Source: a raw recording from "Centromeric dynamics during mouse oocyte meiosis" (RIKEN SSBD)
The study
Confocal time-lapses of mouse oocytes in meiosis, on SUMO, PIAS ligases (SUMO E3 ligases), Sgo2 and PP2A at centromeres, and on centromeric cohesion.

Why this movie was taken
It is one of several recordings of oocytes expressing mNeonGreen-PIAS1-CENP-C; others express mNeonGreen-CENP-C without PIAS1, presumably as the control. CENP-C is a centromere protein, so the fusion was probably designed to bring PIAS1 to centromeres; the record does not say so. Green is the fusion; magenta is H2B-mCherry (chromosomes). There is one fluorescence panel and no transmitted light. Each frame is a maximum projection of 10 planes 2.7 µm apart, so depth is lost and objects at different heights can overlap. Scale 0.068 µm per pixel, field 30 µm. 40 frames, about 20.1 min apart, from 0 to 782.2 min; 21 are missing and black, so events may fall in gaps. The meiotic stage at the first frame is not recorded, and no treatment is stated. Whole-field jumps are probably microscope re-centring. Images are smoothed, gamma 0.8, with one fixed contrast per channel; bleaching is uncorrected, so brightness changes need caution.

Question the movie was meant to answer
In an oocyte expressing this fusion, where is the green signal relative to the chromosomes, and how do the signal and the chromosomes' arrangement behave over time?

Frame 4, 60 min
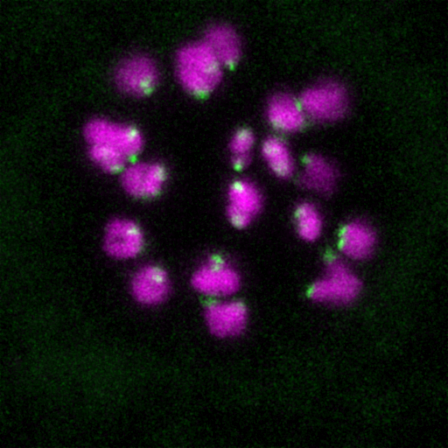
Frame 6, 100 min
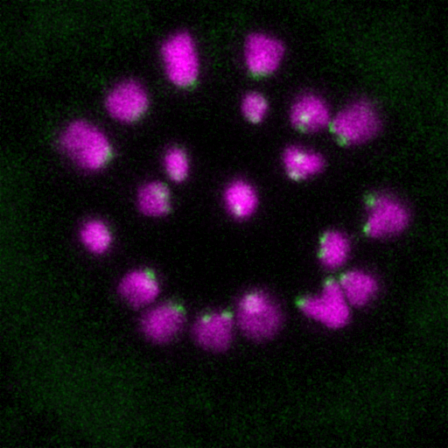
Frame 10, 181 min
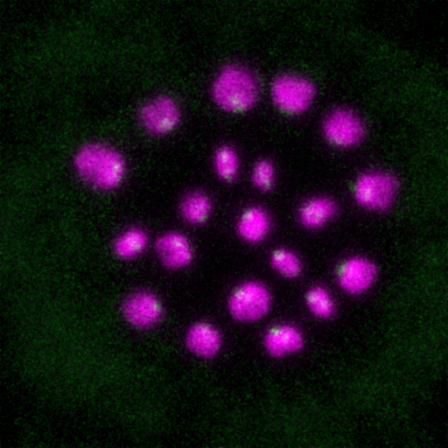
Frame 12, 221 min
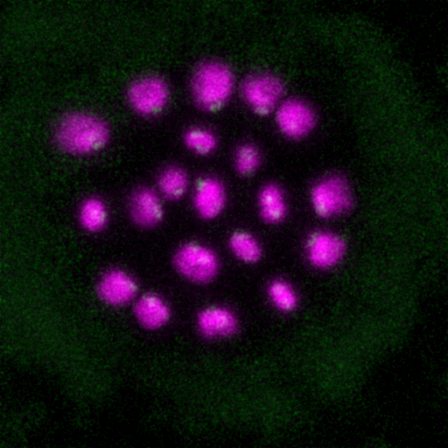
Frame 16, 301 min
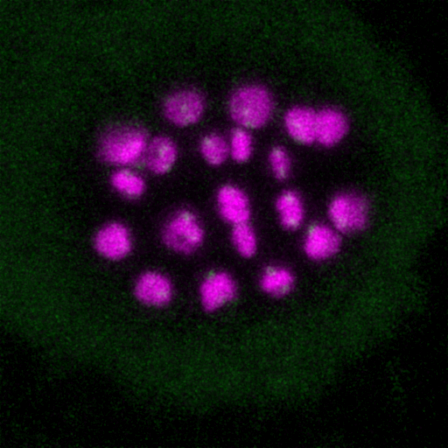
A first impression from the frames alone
PIAS1-CENP-C fades from centromeres during meiosis I, before any division. Seen: bright dots at 60 min are faint specks by 301-321 min. The notes put the loss at about three-quarters, against roughly 10-20% over similar times in two same-date CENP-C-only oocytes. CENP-C is normally a stable inner kinetochore protein, so a loss this large is unexpected if the CENP-C part alone decides binding. Inference: PIAS1 may SUMOylate itself, CENP-C or neighbouring proteins and so promote release or degradation, or the larger fusion may compete poorly with endogenous CENP-C. Bleaching, depth, expression level and the spreading of each dot's signal are not excluded, and few oocytes were compared.

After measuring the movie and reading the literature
PIAS1-CENP-C fades at centromeres, unevenly between oocytes
In this mouse egg cell a centromere protein fused to the SUMO ligase PIAS1 lost about three-quarters of its centromere signal before the first division, but of two sister recordings only one clearly faded more than cells with the protein alone, and the cause was not tested.

No test of mechanism was possible: there is no ligase-dead fusion, expression or light-dose match, FRAP, SUMO or endogenous CENP-C staining, or raw z-stack. What follows concerns where the signal goes, not why.

In the main oocyte, the PIAS1-CENP-C fusion starts meiosis I as bright centromere dots that fade steadily. The median dot falls from 4322 at 60 min to 1164 at 321 min, before any division. Averaged over 301-321 min, the loss is 76% after noise subtraction, and 72-77% by two measures that resist clipping. The dots remain several times above the noise.

These are maximum projections of widely spaced planes, shown with fixed 8-bit contrast, so depth and overlap could alter individual dots. They are unlikely to have produced a fall this large: dots narrow, the brightest fall too, H2B is steady, and off-chromatin green rises. The baseline is one frame, and 21 frames are missing.

The comparison is weaker than the first reader's. Over matched time, PIAS L5 loses 38% and L7 22%, against 25%, 14% and 19% in three CENP-C-only oocytes. So 2 of 3 PIAS oocytes exceed every control and L7 does not. Just before division L7 has lost 31%, less than dividing control L3 at 38%; a slope fit agrees that L7 is not faster, although its dimmer dots fall more than those of L3 (47% against 31%). The controls' '10-20%' is also too low for L3.

After division the contrast is larger: 3 of 3 PIAS oocytes fall to or near the noise floor, while the one dividing CENP-C control keeps about half its signal. One control is little, and in L5 and L7 cytoplasmic fusion falls too, so part may be loss of total protein.

My preferred but untested explanation is poorer retention or replenishment of the fusion, varying with expression (about 0.45). Ligase-driven eviction is possible (about 0.15): in human cells excess SUMO removes CENP-C from centromeres (PMC6981222; also). Bleaching adds to every movie and could differ between constructs if they exchange differently.

The likely source, Ding et al. 2018, could not be opened; its Figure 2A probably shows these oocytes. I found no published report of the fading. What remains is a caution for users of this tether: its centromere signal can be much reduced by, and close to undetectable after, the first division.

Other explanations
1. Ligase activity drives removal (SUMOylation of CENP-C, itself or neighbours). For: excess polySUMO removes CENP-C from human centromeres; worm PIAS auto-sumoylates. Against: no SUMO or ligase-dead data, and L7 does not show excess loss before division. About 0.15.
2. Photobleaching, possibly of a non-exchanging bound pool. For: uncorrected, every movie fades, and rising cytoplasm with continuing translation does not exclude it. Against: same-date CENP-C L3 and L9 lose 25% and 14% over matched time, not 76%. Laser dose per oocyte is unknown. About 0.15 as main cause.
3. Lower total fusion (degradation or less translation). For: in L5 and L7 the cytoplasm also falls, 13.3 and 7.4 to about 1-3, so their post-division loss may be partly global. Against: cytoplasm does not fall in the main movie. About 0.15.
4. Oocyte-to-oocyte variation with no construct effect before division. For: PIAS losses span 31-76% and overlap control L3; 3 against 3. Against: two PIAS oocytes exceed every control, and the post-division difference is large. This is compatible with the other explanations rather than exclusive.
5. Depth, projection, overlap or display artefact as the main cause of the main-movie loss. About 0.05; see the full report.

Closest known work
Nearest: PMC6981222 (opened). SENP6 loss gives hyper-SUMOylated CENP-C and CENP-I and loss of CENP-C from centromeres without lower cell levels. Same: SUMO balance governs CENP-C retention. Differs: human cycling cells, protease loss. What is left as new is only the descriptive fading of a PIAS1-CENP-C fusion in mouse oocytes; a SUMO cause is not shown here.
PMC6726658 (opened): SENP6 knockdown depletes CENP-C and other CCAN from chromatin; same differences.
PMC10172491 (opened): review, excess SUMOylation plus p97 strips the CCAN.
PMC13679647 (opened): mNeonGreen-CENP-C from injected mRNA localises to mouse oocyte kinetochores; no PIAS fusion.
PMC5222697 (opened): PIAS orthologue GEI-17 auto-sumoylates; ring complex disassembles at anaphase in worm oocytes.
PMC12436617 and PMC9194678, opened, cite Ding et al. PMC8629431 (opened) has no SUMO or PIAS text.

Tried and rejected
Construct-wide faster loss before division: narrowed to 2 of 3 oocytes after a check, because L7 (22-24%) lies inside the controls (14-28%).
Unequal clipping as the cause: tested in a check. Controls start more clipped (31-52% of dots) than the main movie (13%), which could hide control loss; an outer ring gives nearly the same losses and dots ranked 16-40 give no larger control loss, so clipping does not explain the main movie.
Signal spreading: rejected, dots narrow.
Missed z-planes: disfavoured, brightest dots also fall.
Gamma: uncorrected losses 62, 37 and 20% for PIAS L18, L5 and L7 against 14, 14 and -2%.
Total green over chromatin: abandoned, cytoplasm makes it negative in the main movie.
Residual PIAS values after division are at or near the null and not interpreted. Searches for a published tethered PIAS1-CENP-C loss found none.

